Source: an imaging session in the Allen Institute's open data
# VIP cells that follow pictures during a run and come to signal their absence at rest

VIP interneurons in mouse visual cortex are known to behave in two ways. When pictures are new, they respond to the pictures. When pictures are familiar, they are suppressed by them and become active in the gaps, above all when an expected picture fails to appear. This session followed twelve VIP cells with pictures that were neither new nor well known: the mouse had met them in only two earlier sessions.

The cells showed both behaviours. During the mouse's brief runs, pictures excited them and a missing picture let their activity fall. At rest they nearly ignored the pictures, and a missing picture made their activity rise. That rise was absent at first and built up over an hour of unrewarded viewing. When the pictures finally stopped, the resting cells became many times as active and stayed so for five minutes. What a VIP cell reported depended on what the animal was doing and on how long the session had lasted.

## The circuit and the experiment

VIP cells, named for the vasoactive intestinal peptide they contain, are inhibitory neurons that mainly inhibit other inhibitory neurons. Their chief targets are somatostatin cells, which restrain excitatory pyramidal cells and also inhibit VIP cells in return. Active VIP cells can therefore loosen inhibition in the cortex around them. Other work shows that running excites them, partly through acetylcholine (Fu et al., 2014; Pakan et al., 2016), and that high-contrast patterns suppress them (Millman et al., 2020). The contrast between new and familiar pictures comes from mice performing a task for reward (Garrett et al., 2020). That study left open whether passive exposure could produce the switch.

The cells here lay 175 µm deep, in layer 2/3 of primary visual cortex, in a 160-day-old female mouse. They carried the calcium indicator GCaMP6f and were imaged 31 times a second. The mouse had been trained to report picture changes, but on this day the lick spout was withdrawn. She was free to run on a disc.

For an hour, one of eight natural images appeared for 0.25 s every 0.75 s, with grey in between. The image changed 353 times and was omitted 193 times. Five minutes of grey screen came before and after, and a short film, shown ten times, ended the session. A faint trace of screen light in the recording confirmed stimulus timing to about one imaging frame.

Activity is given as the percentage rise in fluorescence over a cell's quiet baseline (ΔF/F), after subtracting the signal of the surrounding tissue. That baseline includes background signal, so the percentages understate the true changes, most of all in dim cells. Values are averages over the twelve cells unless stated. "Rest" means no running in the preceding ten seconds or the following five.

## 1. A few short runs hold most of the activity

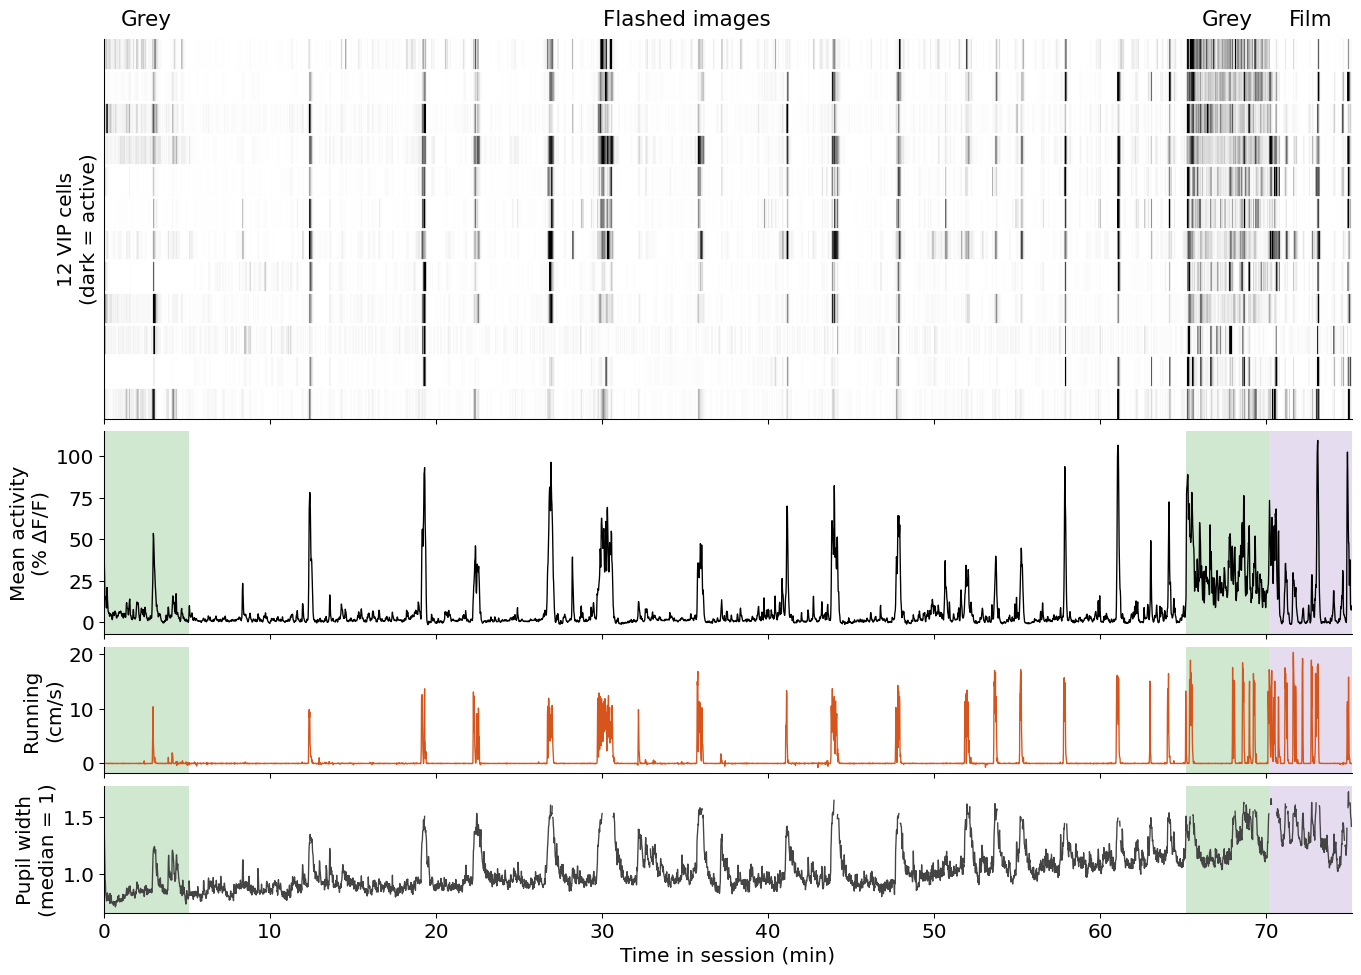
The figure shows the whole session, with one row per cell above the population mean, running speed and pupil width. The mouse ran for only 7% of the image hour, chiefly in 17 bouts with a median length of 14 s. She moved at about 8 cm/s. Those few minutes held 73% of the hour's spiking activity, as inferred from the calcium signals. Mean activity was 41% during running and 2.3% at rest. All twelve cells increased beyond chance, but very unequally: the brightest reached nearly 200%, the median cell about 30%, and one rose only slightly.

The cells began to stir in the second before the disc turned, but their main rise was slow. Speed reached half its peak 0.5 s into a bout and the pupil at 0.7 s. The VIP population took 2.1 s and peaked at about 5 s, when the mouse was already slowing. Individual cells reached half their peak between 1.5 and 4.3 s. Inferred spiking rose as slowly, which argues against the indicator's slow decay alone causing the delay. Faster bouts were not reliably more effective.

Activation by running is a standard result. Its slow course here suggests that the cells follow a state that accumulates during a run, plausibly through acetylcholine and other modulators, more closely than they follow the legs.

## 2. Running lets the pictures through

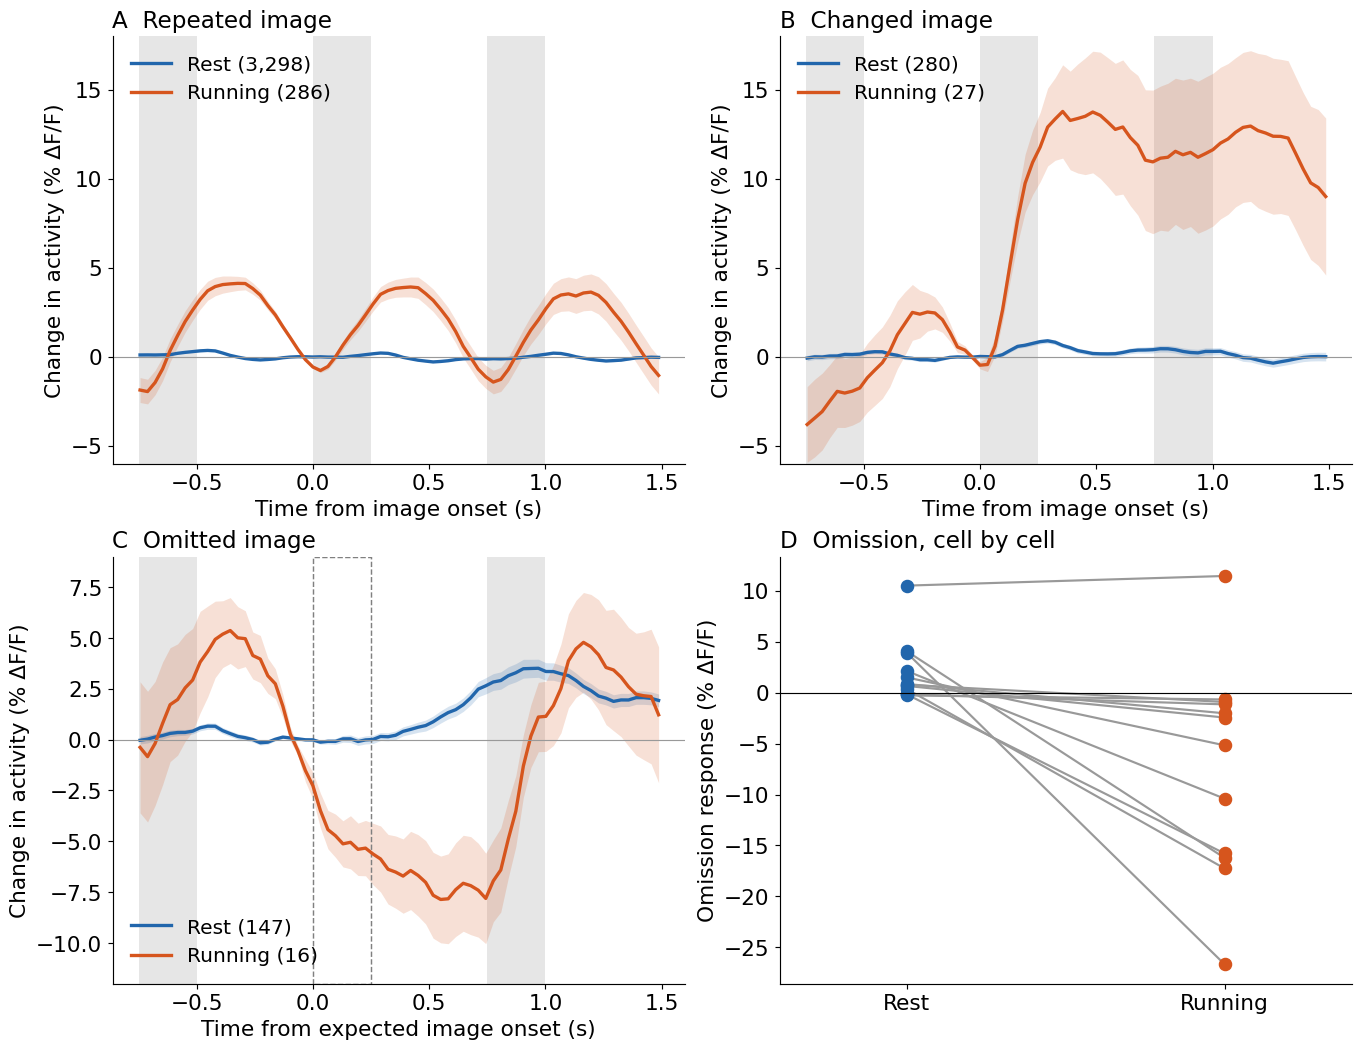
In these plots grey bars mark images, the dashed box marks an omitted image, bands show standard errors and brackets give the number of trials.

At rest, a repeated image raised activity by just 0.07%, measured 0.15–0.45 s after onset. During running the same images raised it by 3.3% (95% interval across bouts, 2.0–5.3%). Eight of the twelve cells then followed the flashes reliably, and the population response was positive in 16 of the 17 bouts. The eight images were not equally effective, evoking from about zero to 9%, although each appeared in only a few runs.

A change of image was far more effective than a repeat. It evoked 12.3% during running, beginning about 0.1 s after onset, against 0.67% at rest. Seven cells significantly preferred changes during running, and five of them did so at rest as well. The advantage remained after allowing for image identity and speed. It needed no reward on the day, although changes had earned the mouse water throughout her training.

One presentation used up most of the advantage of a changed image, and later repeats during running stayed at roughly 2–4%. The cells kept following the flashes through long runs. Measured against the slow rise and fall of activity in eight such bouts, a repeat evoked 3.4% in the first five seconds and 3.8% after ten.

A wide pupil was not enough to admit the pictures. With the pupil 20–40% wider than its session median, and the same allowance for slow trends, images evoked 4.8% if the mouse was running and 0.2% if she was still, mostly in the wake of a run. Image-locked sideways movement of the brain was negligible.

The likely mechanism is a threshold. Visual input reaches VIP cells in both states, as the small resting response to changes shows, but it may produce many spikes only when running has depolarised them. The preference for changes could be inherited from excitatory neurons that adapt to a repeated image. Calcium indicators under-report sparse firing, so the ratio between the states is probably smaller in spikes than in fluorescence.

## 3. A missing picture has opposite effects at rest and in a run

At rest, an omission raised activity by 2.0%, measured 0.55–0.8 s after the image was due (panel C above). Seven cells responded significantly, and three supplied about three quarters of the total. Nothing happened at the moment the image should have appeared. Activity started to climb about 0.35 s later, ramped through the rest of the gap, and turned down about 0.2 s after the next image arrived. The disc did not move during these responses.

During running, an omission lowered activity by 7.3% (interval 2.8–12.0%), which still left it far above resting levels. Eleven of the twelve cells fell on average (panel D). Inferred spiking in the slot of the missing image dropped to about 40% of its usual level. The running omissions were not simply drawn from a different part of the hour, because the resting omissions nearest to them in time gave a rise of 3.3%.

The two signals did not belong to separate sets of neurons. Five cells both followed images during running and ramped during omissions at rest. One of them gained 4% from an omission at rest and lost 16% during a run. There was also an exception. The cell with the strongest ramp, 10.5% at rest, did not follow repeated flashes during running, and it rose by a similar though statistically uncertain amount in running omissions.

Only 16 omissions came during running, and activity fell in seven of the nine bouts that held them, so this half of the result is less secure. A small ramp could be hidden under the fall. Garrett and colleagues did see omission ramps in running mice viewing familiar images, so the reversal may be particular to less familiar ones, or to this mouse's brief runs.

Neither sign requires a prediction. In a run, the cells presumably lose an excitatory input and their calcium decays. At rest, they probably escape from inhibition left behind by the last image. Electrode recordings in this task likewise found that visual cortical firing ramps smoothly through an omission, without a distinct response when the image is due (Science Advances, 2025, 11:eadv5651).

## 4. The omission ramp is built within the hour

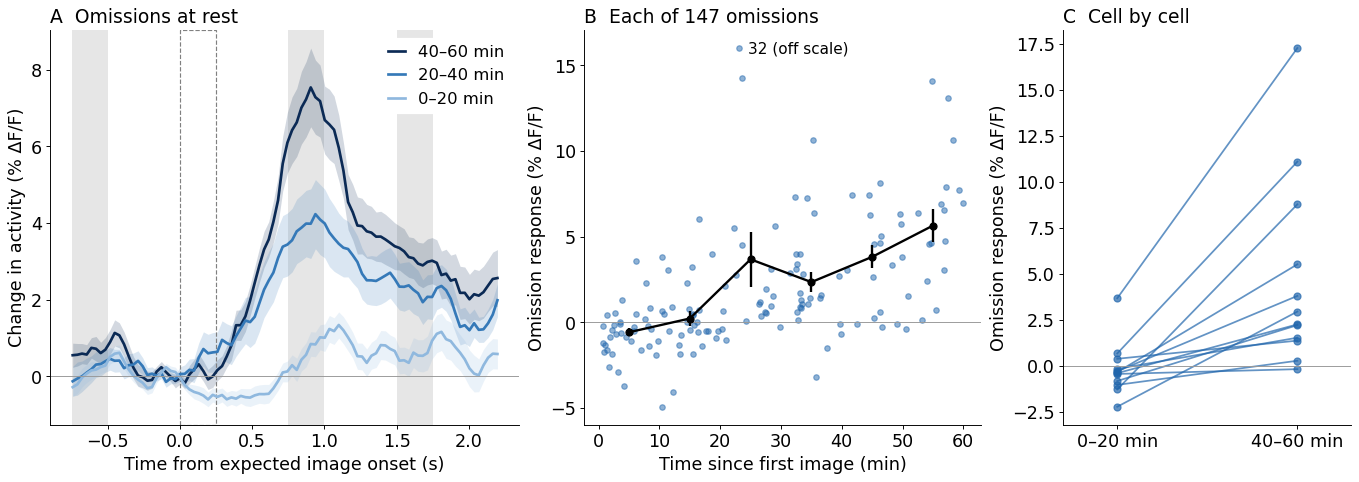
The resting average hides a large change. In the first twenty minutes, omissions evoked −0.2%, with at most a small, late bump around the return of the image. They evoked 2.9% in the middle twenty minutes and 4.7% in the last twenty. Across 147 resting omissions, the rank correlation between response and elapsed time was 0.63. Early on, 9% of omissions produced a response larger than 95% of ordinary image cycles, close to chance. By the last third, 69% did. All twelve cells shifted upward, eight of them significantly. The strongest cell led the others, with no clear ramp in the first ten minutes and one of 7% in the next ten.

The small resting responses to images moved the other way. The response to repeats fell from 0.26% in the first third to about zero in the last. The response to changes was 1.35% in the first ten minutes and 0.50% afterwards. Over the hour, the resting cells thus passed from a weak version of the pattern described for new images to the pattern described for familiar ones.

Arousal is the obvious rival, because the resting pupil widened by about a quarter over the hour. Yet omissions with similar pupil widths still gave −0.2% early and 4.5% late. With pupil width held constant, the correlation with time remained 0.53. With time held constant, the correlation with pupil width vanished (−0.09).

Nor did the recording simply become more sensitive. Some cells brightened and others dimmed about twofold over the hour, probably as the focal plane drifted, but the six that dimmed also gained an omission response, though a smaller one. Activity during running did not grow: it was 43%, 43% and 38% in the three thirds.

The mouse had met omissions in twelve earlier sessions, so she was not discovering them. One possible mechanism is growing familiarity with these images. Somatostatin cells in layer 4 respond more strongly as a stimulus becomes familiar over days (Hayden et al., 2021), and a faster version of that change could deepen the suppression of VIP cells and their rebound from it. Against a complete switch, running still exposed image responses late in the hour (5.2%, compared with 5.7% early and 1.5% in the middle). Another possibility is a slow rise in VIP excitability that has nothing to do with these particular pictures. One session cannot separate the two or show that the change lasts.

## 5. After the hour, a grey screen releases strong activity

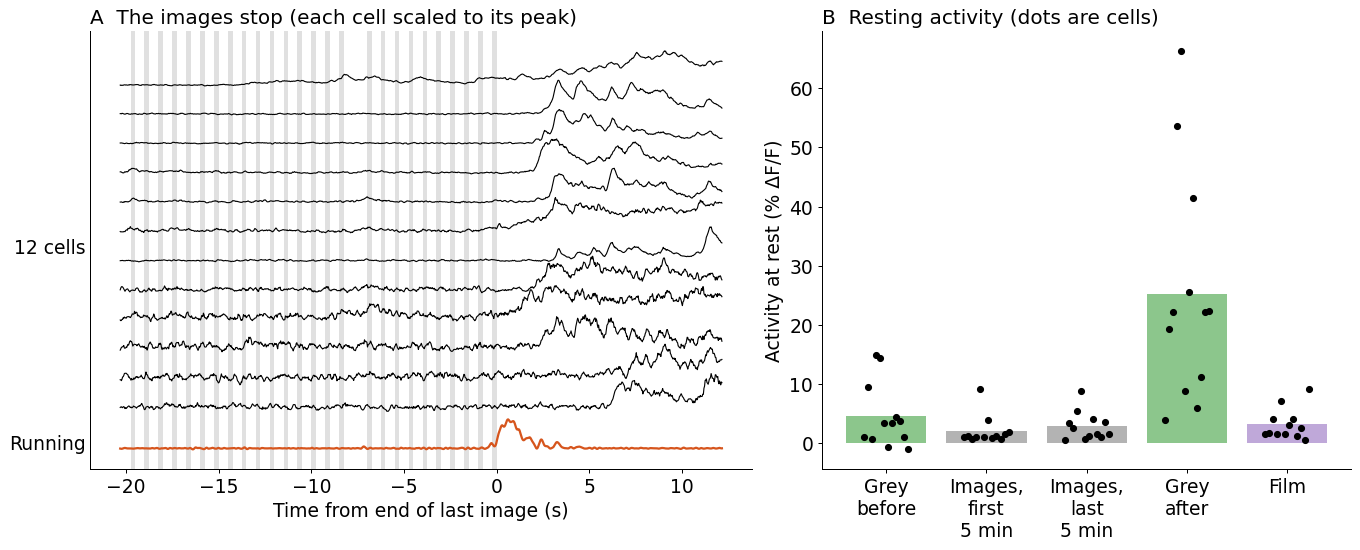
About three seconds after the last image, most of the cells burst together, and the population briefly exceeded 100% (panel A). The mouse had begun a short run just as the images ended, so the burst itself is ambiguous. What followed did not need running. At rest in front of the grey screen, activity averaged 25%, against 2.9% in the last five minutes of images, and inferred spiking was about ten times higher. Every cell increased significantly. The level was about 30% in the first minute and still 22% in the last two.

The film brought resting activity back down to 3.2%, although eleven cells kept weak responses that recurred across its repeats. With pupil width matched, resting activity was 25% on grey, 3.4% during late images and 2.5% during the film. By the end of the session, the quiet of these cells therefore seems to have been largely imposed by the stimulus. Two very different kinds of patterned input produced it, so the suppression was not specific to the eight images.

This was not so at the start, when the same grey screen yielded only 4.6% and there was little for the pictures to hold down. The far stronger activity afterwards could be an after-effect of an hour of stimulation. It could also reflect arousal, since the pupil was much wider by then and the two grey periods cannot be matched for it. During running, the screen made little difference to the mean level: 44% on the final grey, 41% during images and 40% during the film.

Suppression by contrast is known for VIP cells and is usually attributed to somatostatin cells. A reasonable guess is that the growing ramp and the final release are one process seen through gaps of different lengths. An omission gives 1.25 s of grey, enough for the start of an escape, and the closing screen gives minutes. The support is only partial. Cells with larger ramps tended to be more active on grey (rank correlation 0.56, of borderline significance), but that relation disappeared once each cell was scaled by its activity during running.

## 6. During the images, a run leaves the cells quieter than before

Between 10 and 40 s after a run, activity averaged 1.0%, compared with 3.0% over the same interval before it. It was lower after 15 of the 17 bouts, and inferred spiking fell to about a quarter. It had largely recovered one to two minutes after the run. The dip is also clear against that later period, so it is not just the absence of a build-up before running.

During this lull the pupil, though shrinking, was still 7% wider than before the run. A wide pupil usually goes with active VIP cells, but here the two came apart. All twelve cells dipped on average, which argues against a small shift of focus that would brighten some and dim others. Omissions in the minute after a run still evoked 2.2%, so the cells remained able to respond.

The cause is unknown. Intense firing could leave a slow hyperpolarising current, or modulatory input could undershoot after a bout. Any such effect is probably weak, because no lull was evident on the final grey screen. There, resting activity was about 26% both within 40 s of a run and later.

## 7. The cells fluctuate together in every state

Over the image hour, the average correlation between two cells was 0.51, and a single shared signal accounted for 58% of the variance. Much of this came from the alternation between running and rest. Fast fluctuations, with the average stimulus response removed, were less strongly shared. They correlated at 0.21 during running, 0.11 at rest among images and 0.23 at rest on the final grey screen. The low middle value arises because measurement noise swamps nearly silent cells. With that noise discounted, the correlation lay between 0.2 and 0.3 in all three conditions. In each of them nearly all of the 66 pairs were positive, while time-shifted traces averaged below 0.04. Neighbouring cells were not reliably more alike than distant ones.

Some pairs were closer than others. During running, the three cells with the largest image responses correlated at about twice the average. The pattern of strong and weak pairs repeated well between separate halves of the resting image data (0.86), and moderately within the grey period (0.43), but the first did not predict the second (0.03). That need not mean that the cells changed partners. The pattern among images largely reflected which cells were active enough to measure, and among the five clearest cells the two patterns agreed moderately (0.55).

The simplest reading is a broad common input that persists whether the mouse runs or rests and whatever the screen shows. More selective inputs may overlie it, but twelve cells are too few to establish them or to define subtypes.

## What this says about the circuit

In this one mouse, VIP cells were most active in two situations: when the animal ran, and when patterned input was withdrawn late in the session. Running made them responsive to pictures, especially changed ones. At rest they barely responded to pictures and, as the hour passed, became increasingly active in the gaps.

If their output releases pyramidal cells from inhibition, that release would coincide with changing visual input in a moving animal and with the lack of input in a still one. This remains an inference. Neither somatostatin nor pyramidal cells were recorded, and other work finds that running during visual stimulation activates somatostatin cells too (Pakan et al., 2016). What the session shows directly is that the same cells can look tuned to a change of picture or to its absence within one hour, depending on the animal's movement and on when they are observed.

